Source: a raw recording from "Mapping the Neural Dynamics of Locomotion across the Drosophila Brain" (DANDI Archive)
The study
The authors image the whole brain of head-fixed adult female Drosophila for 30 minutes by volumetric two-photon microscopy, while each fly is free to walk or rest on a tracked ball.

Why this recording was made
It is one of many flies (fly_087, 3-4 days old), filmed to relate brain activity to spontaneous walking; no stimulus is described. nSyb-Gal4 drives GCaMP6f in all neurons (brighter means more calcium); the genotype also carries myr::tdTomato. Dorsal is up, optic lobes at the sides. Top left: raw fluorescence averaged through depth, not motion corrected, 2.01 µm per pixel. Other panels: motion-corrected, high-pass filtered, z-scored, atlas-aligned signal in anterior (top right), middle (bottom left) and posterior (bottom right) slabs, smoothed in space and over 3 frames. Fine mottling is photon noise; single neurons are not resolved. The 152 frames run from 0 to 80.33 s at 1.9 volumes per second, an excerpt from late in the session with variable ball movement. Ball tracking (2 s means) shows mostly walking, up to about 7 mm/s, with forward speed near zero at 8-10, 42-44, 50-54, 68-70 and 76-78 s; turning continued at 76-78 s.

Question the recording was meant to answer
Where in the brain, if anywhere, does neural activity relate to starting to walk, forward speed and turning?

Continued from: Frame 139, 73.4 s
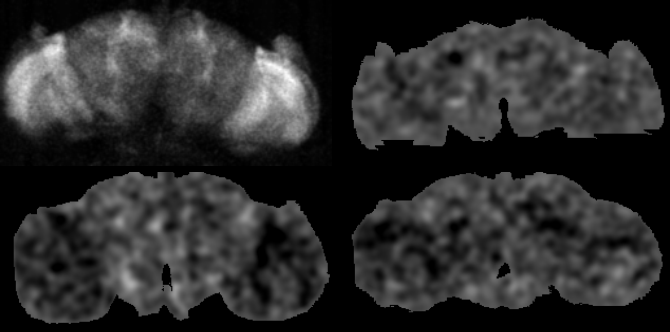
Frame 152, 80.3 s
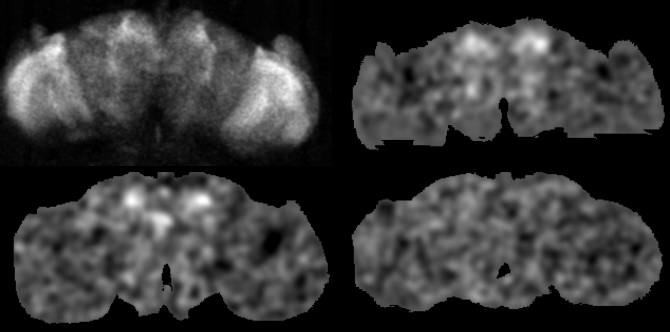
The fly's brain finishes recovering, enters a fifth trough around the tracked stop, then rebounds centrally. By 74.5 s the lobe on the previously darker side overshoots with a focal high. The same side then shows a posterior central focus at 75.5 s and a mild, diffuse lobe excess to 76.6 s. That excess overlaps with turning at near-zero forward speed, but it began earlier and the turn's direction is unknown.

Dorsal lows start near 75.5 s and are deep by 77.7-78.2 s, when both lobes are also low. Turning continues at 63 degrees/s and does not prevent the trough, so lost forward drive fits better than complete immobility. Central neuropil recovers by 79.3 s while the lobes lag, as after the 52 and 70 s pauses; one keeps a compact low throughout. Patches on both sides of the oesophagus brighten as the recovery begins, at about 79.3 s, perhaps from movement feedback or motor preparation.

By 80.3 s paired dorsal neuropil, probably near the mushroom body lobes, and the central-complex candidate are bright, as locomotor, turning or heading input might produce. The brain has moved by less than 0.2 µm in the image plane, so such a shift does not explain this. Across the excerpt, troughs accompany every tracked forward pause but also occur during slow walking and, dorsally, without slowing; brain-leg order stays unresolved.

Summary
Neurons across this fly's brain share signals that change with its behavioural state. GCaMP6f reports the pooled calcium of sensory, integrative and motor circuits. During walking, activity was uneven. One optic lobe was raised at 0 s, 15-20 s and 31-32 s, while both responded at 58-60 s during fast walking. Around each tracked forward pause, much of the brain fell into a calcium trough (about 9, 43-44, 50-54, 68-71 and 78 s), and a further trough at 28-29 s came with slowing to 1.7 mm/s. The troughs usually began centrally and were deeper in the same optic lobe each time; both lobes fell deeply at 52 s and 70 s. That lobe also rose furthest, swinging about 1.5 times as far as its partner, so much of the lopsidedness is a fixed difference rather than repeated turns. Signal returned within seconds as movement resumed, and sometimes overshot, as at 56.4 s or in paired dorsal neuropil at 80.3 s. Raw fluorescence fell and rose with these events, while the brain stayed within about 0.6 µm in the image plane except at 9.0 s and 52.7-55.3 s. Changing calcium is therefore the likeliest source, with shifts in depth not excluded.

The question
The movie answers it partly. Forward walking is the best-supported relation: all five pauses coincide with broad troughs, and across 2 s means the brain-wide signal follows forward speed (r about 0.84; about 0.7 when near-stationary periods are left out). The relation is not strictly graded, because signal did not stay raised throughout walking and high-pass filtering hides slow components. Turning speed adds most in the paired dorsal neuropil and the central-complex candidate (partial correlation about 0.65 with forward speed held constant) and little in the optic lobes (0.1-0.3). This fits the dorsal low at 2.1 s, when turning slowed but walking did not, but not the one at 59.6 s. Left and right turns cannot be compared, since direction was not available. At 76-78 s turning continued while the trough developed, so turning alone did not maintain the signal. Restarting accompanies recovery, often with fast turning first (54-56 s), but 2 s averages prevent deciding whether brain or legs lead. In other flies, most walk-related regions became active at or after walk onset (PMC10168698), and the walking-related rise persisted in visually impaired flies (PMC6395010), so it need not be visual.

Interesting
1. Central neuropil often changed before the optic lobes: it fell about half a second earlier at most stops and recovered earlier at 54-55, 71-74 and 79-80 s, and before one lobe at 44-46 s, but not after the 9 s pause. Four other flies in this dataset also showed optic lobes lagging by about one volume. Locomotor drive could reach central circuits before visual drive rebuilds. Confidence is moderate for the order, low for the cause. Repeating in darkness, with fast tracking and many restarts, would separate them.

2. Paired dorsal neuropil, probably near the mushroom body lobes, and a midline central-complex candidate swung together, low at 23.4 s and high at 36.2 and 80.3 s, partly independently of forward speed. The dorsal pair and midline site also rose and fell together in four other flies, and in one that hardly walked forward they followed turning. They might share turning-related or modulatory input, such as dopamine. Confidence is moderate for the co-variation, low for the cause. Imaging identified dopaminergic, Kenyon and central-complex neurons, with the myr::tdTomato signal as a control for depth shifts, would test this.

3. Patches beside the oesophagus brightened while other regions were low (8.5-9.6, 42.6-43.1 and 70.8-72.9 s) and around restarts (45 and 79.3 s). They could carry postural or grooming signals, movement feedback or motor preparation; in other flies some regions around the oesophagus activate before walking (PMC10168698). Confidence is low, since ventral tissue darkened at 50 s and the brain shifted at 9.0 s. Leg video with imaging of ascending or descending neurons would test it.

